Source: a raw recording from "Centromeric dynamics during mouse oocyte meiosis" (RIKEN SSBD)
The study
Confocal time-lapses of mouse oocytes in meiosis, on SUMO, PIAS ligases (which attach SUMO to proteins), Sgo2 and PP2A at centromeres, and on centromeric cohesion.

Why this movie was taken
It is one of several recordings of oocytes expressing dominant-negative PIAS tethered to kinetochores through a Rec8 fragment fused to CENP-C. Here the fragment is, by its name, non-cleavable (nc; "mut" in the file name); companion movies use the cleavable form. The comparison presumably tests whether cutting the linker matters; this purpose is inferred. Left panel: fluorescence, green mNeonGreen on the fusion, magenta H2B-mCherry (chromosomes), a maximum projection of 10 planes 2.6 µm apart, so depth is lost and small structures between planes may be missed. Right panel: transmitted light, middle plane only. Field 30 µm, 0.119 µm per pixel; 145 frames about 5.58 min apart, 0 to 803.2 min. The stage at the first frame is not recorded. Whole-field jumps are probably microscope re-centring. Images are smoothed, gamma 0.8, with fixed contrast per channel, so a weak channel can show mostly background; bleaching is uncorrected. Five frames are missing and black.

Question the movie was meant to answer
Where is the tethered fusion over time, and how do the chromosomes behave in an oocyte expressing it?

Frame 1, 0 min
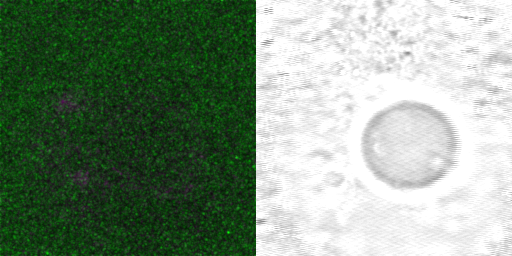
A mouse oocyte pairs its homologous chromosomes as bivalents, held together by Rec8 cohesin distal to crossovers. At anaphase I, separase cleaves Rec8 along the arms, while Sgo2-PP2A protects the pericentromeric pool so that sister chromatids stay joined until meiosis II. PIAS ligases attach SUMO to proteins, and here a dominant-negative PIAS is to be held at kinetochores by CENP-C, through a Rec8 fragment that separase probably cannot cut. The experiment asks where this fusion sits and how chromosomes behave while it stays tethered.

The oocyte appears to be still in prophase I arrest, with its nucleus (the germinal vesicle) intact. The evidence is a smooth, sharply bounded sphere about 11 µm across, the size expected of the compact nucleolus of a mouse oocyte, which normally disperses around nuclear envelope breakdown. H2B-mCherry marks only faint, diffuse patches, some beside the nucleolus and others well away from it, consistent with decondensed chromatin spread through the nucleus; no individual bivalents are visible. The fusion shows no kinetochore foci above the background. If it was supplied as injected mRNA, as is usual in oocytes, both proteins may still be accumulating, but a dim fusion could also be lost in the noise at this contrast.

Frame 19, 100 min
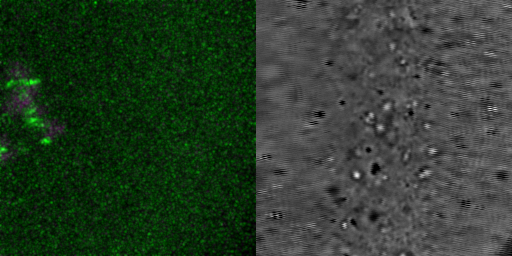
The oocyte has left prophase I arrest: its nuclear envelope broke down between about 39 and 50 min, and it is now in prometaphase I. At 33 min the nucleus still has a clear boundary around a nucleolus about 10 µm across; the nucleolus shrinks by 39 min, and by 45 min only a small dark body, probably its remnant, lies in a granule-free zone. That body can be followed to about 78 min, and a thin wrinkled line along the edge of the zone at 73-84 min may be leftover envelope. H2B-mCherry has gathered into separate condensed patches.

The fusion reaches the chromosomes over the same window, going from no clear foci at 45 min to bright clusters at 50 min, presumably at centromeres through CENP-C. Beforehand the nucleus was clearly darker than the cytoplasm, at about half its displayed mNeonGreen level, and it began to fill by 45 min. The fusion was therefore probably kept out until the envelope opened, a simpler reading than slow accumulation.

Clumped foci then resolve into smaller ones. The chromosome group narrows in view mainly because it is moving across the edge of the field; its extent along that edge falls only slightly, so gathering by an assembling spindle is not shown. At 100 min some signals form streaks up to about 4 µm long: either stretched kinetochores or neighbours overlapping in projection. Alignment cannot be judged.

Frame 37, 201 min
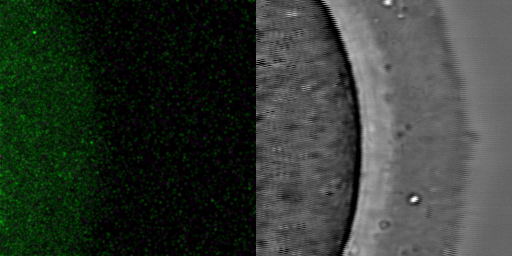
The oocyte's chromosomes can no longer be followed, because the whole cell has shifted relative to the field. The last ones still carry bright fusion foci beside H2B-mCherry at 123 min, and one focus remains at the field's edge at 128 min, so the fusion stayed at the chromosomes until at least about 80-90 min after nuclear envelope breakdown; by 134 min none are in view. The plasma membrane and then the zona pellucida enter from the opposite side, the membrane moving about 17 µm between 134 and 201 min. Where both are visible they move together at roughly constant spacing, so this is displacement of the cell or stage, not shrinkage. The disappearance therefore says nothing about loss of the fusion or chromosome segregation.

The diffuse mNeonGreen signal falls steeply at the oocyte's edge, so much of it comes from the cytoplasm, probably unbound fusion plus some autofluorescence. The oocyte is probably still in meiosis I, since mouse anaphase I usually comes many hours after envelope breakdown. The visible cortex is smooth, with no polar body on this stretch.

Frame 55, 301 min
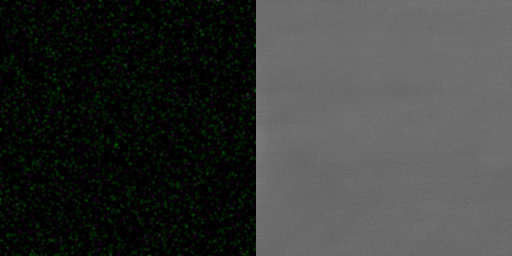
The oocyte has now left the field altogether, so nothing here shows what its chromosomes or the tethered fusion are doing. The outer edge of the zona pellucida moves about 22 µm between 201 and 284 min, with only brief pauses, and only medium remains at 301 min. While both are visible, through 245 min, plasma membrane and outer zona edge stay about 13 µm apart, again pointing to displacement of the whole oocyte. The zona's outer rim is bumpy and granular, and it carries no fluorescence.

The diffuse mNeonGreen signal retreats with the cytoplasm and is absent over zona and medium, supporting the earlier view that it comes from within the cell. The sparse specks persist with no cell present, so they are detector noise, and similar isolated specks earlier should not be read as kinetochores.

About 4 hours after envelope breakdown, a mouse oocyte would usually still be in meiosis I, with bivalents being aligned, but that is only an expectation here. The cortex showed no polar body before it left view.

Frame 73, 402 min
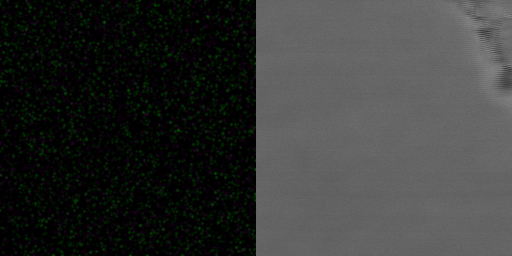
The oocyte stays outside the field throughout this interval, so its chromosomes and tethered fusion still cannot be assessed. Only medium is present through 374 min, and the sparse fluorescent specks have no consistent position, in keeping with noise.

By 385 min a granular, rough-edged body has entered at one corner, on the side opposite to where the first oocyte left, and at 402 min its visible part spans about 8 by 12 µm. It shows no fluorescence above noise. A zona pellucida is a good candidate: the first oocyte's zona was likewise unlabelled, with a bumpy, granular outer rim. A detached cumulus cell or debris cannot yet be excluded. Its growing visible area shows only that more of it is in view, not that it grows.

About 6 hours after envelope breakdown, the first oocyte would be expected in late prometaphase or metaphase I, but nothing here tests that.

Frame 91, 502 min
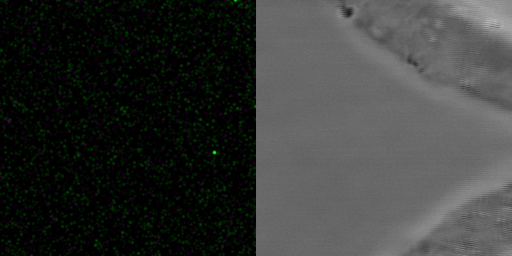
The oocyte's chromosomes and tethered fusion remain out of view, but zonae pellucidae, probably of two oocytes lying side by side, now seem to be entering. The first body, seen only as a corner earlier, is a broad curved band about 7-8 µm thick with a second boundary behind it, as expected of a mouse zona and its perivitelline space; its rough, granular rim may carry cumulus remnants. A second curved edge appears by 474-480 min.

The absence of diffuse mNeonGreen fits a zona, an extracellular glycoprotein coat lacking the fusion, with labelled cytoplasm still out of view. Both bodies enter on the side opposite to where the original oocyte left, which favours neighbouring oocytes over its return, though neither zona can be matched to it. The intermittent advance is probably displacement, not growth.

One bright mNeonGreen focus at 502 min lies over medium without H2B-mCherry, so it is probably noise or a particle, not a kinetochore. Over 7 hours after envelope breakdown, anaphase I could be near in the original oocyte, but this is untested.

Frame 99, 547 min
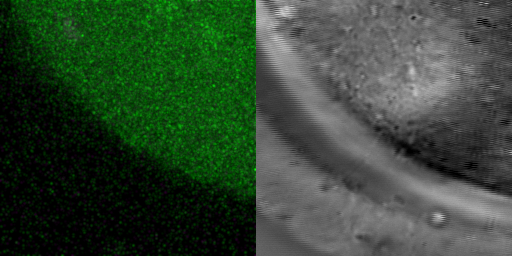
A living oocyte that expresses the fusion is now in view, which settles the reading of the first body as its zona pellucida. Diffuse mNeonGreen signal, first seen at 513 min, fills much of the field by 547 min and ends sharply at the plasma membrane, with a clear perivitelline gap and then the granular zona outside it. Most of the advance follows 530 min, at 6-7 µm per frame, and membrane and zona travel together, so this is displacement of the whole oocyte.

This is probably a neighbour and not the original cell. It comes in from the side opposite to the original's exit, as if the field had simply travelled on to the next oocyte, and its cytoplasm is nearly twice as bright at matching distances inside the membrane. Continued synthesis or a different imaging depth could also raise the signal, so identity stays unproven.

The cytoplasm holds a large unbound pool of fusion. No sharp kinetochore foci are visible, but much of the cell lies outside the field. One faint H2B-mCherry patch, about 2-3 µm across, lies about 5 µm inside the cell edge. It may be chromatin coming into range, but this rests on a single frame. The clock counted from the first oocyte's envelope breakdown may not apply to this cell; neither segregation nor a polar body is visible.

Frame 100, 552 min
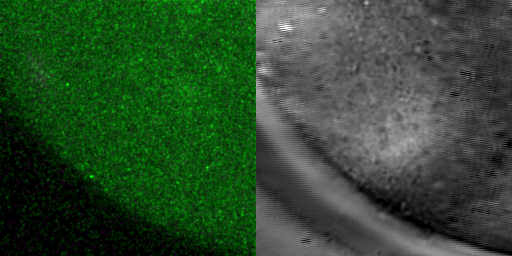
The oocyte is carried further into the field, and the faint H2B-mCherry patch travels with it, so that patch is probably a real structure inside the cell and not noise. Plasma membrane, zona and cytoplasmic granules all advance together by about 6-7 µm in one interval, which is displacement of the whole cell. The patch moves by a similar amount in the same direction and keeps roughly the same distance, about 5 µm, from the cell edge.

The likeliest reading is condensed chromatin near the cortex, perhaps dim because it lies at the limit of the imaged depth; autofluorescent material remains possible. It looks elongated, about 3-4 µm, but is too weak to tell metaphase from anaphase chromosomes. The fusion forms no distinct foci on it, unlike the bright clusters at 100 min, but depth could explain that as well as loss. The diffuse cytoplasmic mNeonGreen pool persists, and the visible cortex is smooth, without a polar body.

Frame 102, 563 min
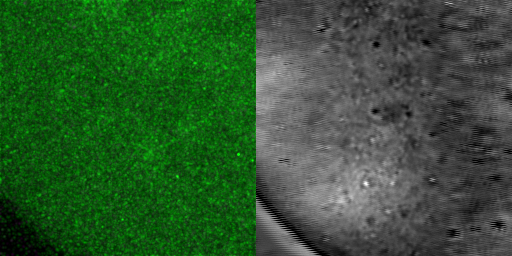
The oocyte is still being carried bodily into the field, and the part now in view shows no chromosomes. Its plasma membrane advances about 7 µm by 558 min and only about 2 µm more by 563 min, with the zona moving ahead of it and mostly leaving view, so the displacement is slowing. The faint H2B-mCherry patch is gone from 558 min. A shift that large would carry it to, or just past, the limit of the field, so its loss does not show decondensation or segregation; a change in depth could also hide it, and its identity as chromatin remains unconfirmed.

The cytoplasm keeps its diffuse mNeonGreen pool, so unbound fusion probably persists. No kinetochore clusters appear, and the isolated bright specks lack H2B-mCherry and do not recur at matching places. Dark and refractile bodies, probably vesicles or lipid droplets, come into the transmitted-light plane, but too few can be matched between frames to separate cytoplasmic flow from a change of region or depth. Meiotic stage remains undetermined.

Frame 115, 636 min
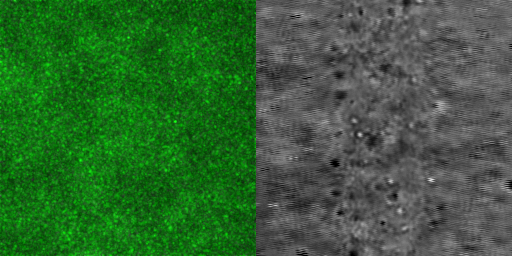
The imaged volume now lies wholly inside an oocyte that still expresses the fusion, but no chromosomes are in it. The plasma membrane leaves view by 575 min, and granular cytoplasm fills the field from then on, so the cell's displacement has carried its edge out. H2B-mCherry shows no condensed patch and the fusion no kinetochore clusters. The chromosomes therefore probably lie elsewhere in this large cell. A spindle near the cortex would fit, but absence here cannot demonstrate its migration.

The diffuse mNeonGreen pool looks slightly brighter and more mottled by 636 min, with soft patches several micrometres wide that do not keep fixed positions. More cytoplasm within the projected planes could explain this, as could continued synthesis; organelles that exclude the fusion might contribute to the mottling. Vesicles or droplets change place between frames, but residual displacement cannot be separated from cytoplasmic streaming. About 10 h after the original oocyte's envelope breakdown, anaphase I would often have occurred, but this is untested here.

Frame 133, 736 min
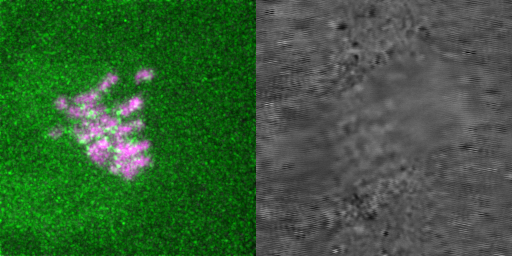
The oocyte now in view shows condensed chromosomes on what looks like a spindle, carrying the tethered fusion. H2B-mCherry first appears as faint bodies at 675-686 min, becomes a dense band about 12 by 5 µm at 692 min and a fuller array at 697 min, just as the transmitted-light plane changes from granular cytoplasm to a smooth zone flanked by granules. The chromosomes therefore probably entered the imaged planes from above or below rather than condensing, and the smooth zone is as expected of a spindle excluding organelles.

The H2B-mCherry is about five times brighter than on the first oocyte's chromosomes at 50-117 min, whereas in a companion oocyte followed throughout it rises only about twofold after early prometaphase. Together with the side it came from, this makes a neighbouring oocyte the likelier reading, so its time since envelope breakdown is unknown.

At 697-720 min rod-shaped chromosomes, the longest about 6 µm, lie roughly parallel across a band, apparently along the spindle axis. By 736 min the array looks looser and wedge-shaped, about 9 µm wide, and a chromosome body has stayed 1-3 µm off one side since 708 min, so alignment is incomplete, though tilt could contribute. No two separating sets appear.

The stage is probably meiosis II. The chromatin covers about 70 µm² with some 14 detectable fusion foci, mostly inside the chromatin; companion oocytes show about 107 µm² and 30-36 foci, often at the outer ends of bivalents, before anaphase I, but 67-77 µm² and 8-13 foci after it. Overlap and the bright cytoplasmic pool, which can hide foci, leave some doubt.

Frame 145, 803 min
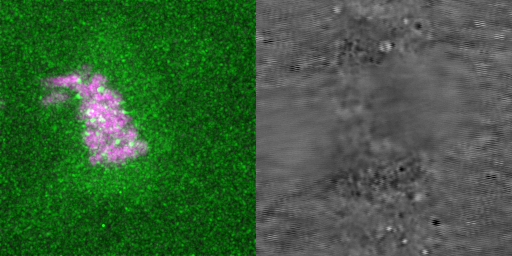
The oocyte's spindle gathers most chromosomes into a plate but fails to hold them all there, and no two-set anaphase occurs by 803 min. The loose array narrows from about 9 µm at 736 min to 6 µm by 759 min, a band about 13 µm long with smooth, probably spindle, zones on both sides and granules at its ends.

One H2B-mCherry body strays toward one side of the plate: its gap widens from about 3 µm at 747 min to 7 µm at 770 min, then closes to about 1 µm at 792 min, and by 798 min no separate body is left there. It probably rejoined the plate, as a chromosome repeatedly losing and regaining spindle attachment might.

On the opposite side, chromatin starts projecting at 764-770 min, and by 786 min a thin strand runs to a round body about 2 µm across. At 792 min that body lies about 7 µm from the plate with a gap in the strand. By 798 min it is at the field's edge, separated from the shortened strand, and at 803 min only a trace of it remains in view; it is not seen to return. Two short rods still project from that end of the plate. The strand could be stretched chromatin under spindle pull, or separate chromosomes overlapping in projection.

The fusion stays as compact foci in and along the plate, and on some outliers. Unstable attachments or lost cohesion could cause these excursions, but neither is shown. The compact chromatin and few, mostly internal foci still favour meiosis II. Companion oocytes also have stray chromosomes after anaphase I, with the cleavable linker as well as the non-cleavable one, so the strays are not peculiar to this linker.

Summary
In mouse meiosis I, Rec8 cohesin holds bivalents together until separase cleaves its arm pool; Sgo2-PP2A protects the pericentromeric pool. Here CENP-C should hold a dominant-negative PIAS at kinetochores through a probably uncleavable Rec8 fragment. At 0 min the oocyte is in prophase I arrest, with an intact nucleus and no fusion foci. Its envelope breaks down between about 39 and 50 min; chromosomes condense and the fusion forms bright clusters on them, still present at 128 min. Displacement then carries the oocyte away, leaving only medium at 301 min.

An oocyte with cytoplasmic fusion enters from the opposite side by 513-547 min. It is probably a neighbour: its cytoplasm is nearly twice as bright and its H2B-mCherry about five times brighter. Its condensed chromosomes are clear from 692 min, with compact fusion foci, and probably in meiosis II. They form a loose array and tighten into a plate by 759 min. One outlier leaves and probably rejoins; another body moves away on the opposite side and is not seen to return. At 803 min chromatin still projects about 5 µm from one end of the plate. No anaphase is seen, but no chromosomes were in reliable view for most of 134-686 min.

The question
Partly answered. The fusion gathers on chromosomes after envelope breakdown (50-128 min) and forms compact foci among condensed chromosomes at 692-803 min, with a diffuse pool in the cytoplasm. Centromeric position is likely but lacks an independent marker. Because the two windows probably show different oocytes, retention through anaphase I was not followed in one cell. Chromosomes in the second window align incompletely: most occupy the plate, but some stray at 708-803 min. Chromatin area and the number and position of foci match companion oocytes after anaphase I better than before it, but no polar body or segregation was seen here. Cohesion and linker cleavage stay unresolved. Stray chromosomes after anaphase I also occur in companions with either linker, so they cannot be assigned to the non-cleavable linker; attributing them to PIAS inhibition needs untethered and uninjected controls.

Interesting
1. A chromosome body moves up to 7 µm off the plate and returns within about 20 min (770-792 min). Unstable kinetochore attachments or weakened cohesion could explain this. The excursion is fairly certain; its cause is not. Faster, finer z-stacks with labelled microtubules, cold-stable fibre assays and chromosome spreads would help distinguish these causes.

2. The chromatin strand at 786 min, and the round body that is separate from it at 792-798 min, could be one stretched chromosome that lost its connection, or several overlapping in projection. The outward movement is clear, continuity uncertain. High-resolution stacks could trace it; cutting the strand by laser and watching for recoil would test tension.

3. From 697 min diffuse mNeonGreen is slightly brighter within several micrometres of the chromosomes than farther away, along its sides as well as near its ends. Fusion might concentrate around the spindle, or nearby organelles might autofluoresce; uneven cell depth could contribute. Confidence is low. Uninjected oocytes, an mNeonGreen-only control and a mitochondrial dye would separate these.

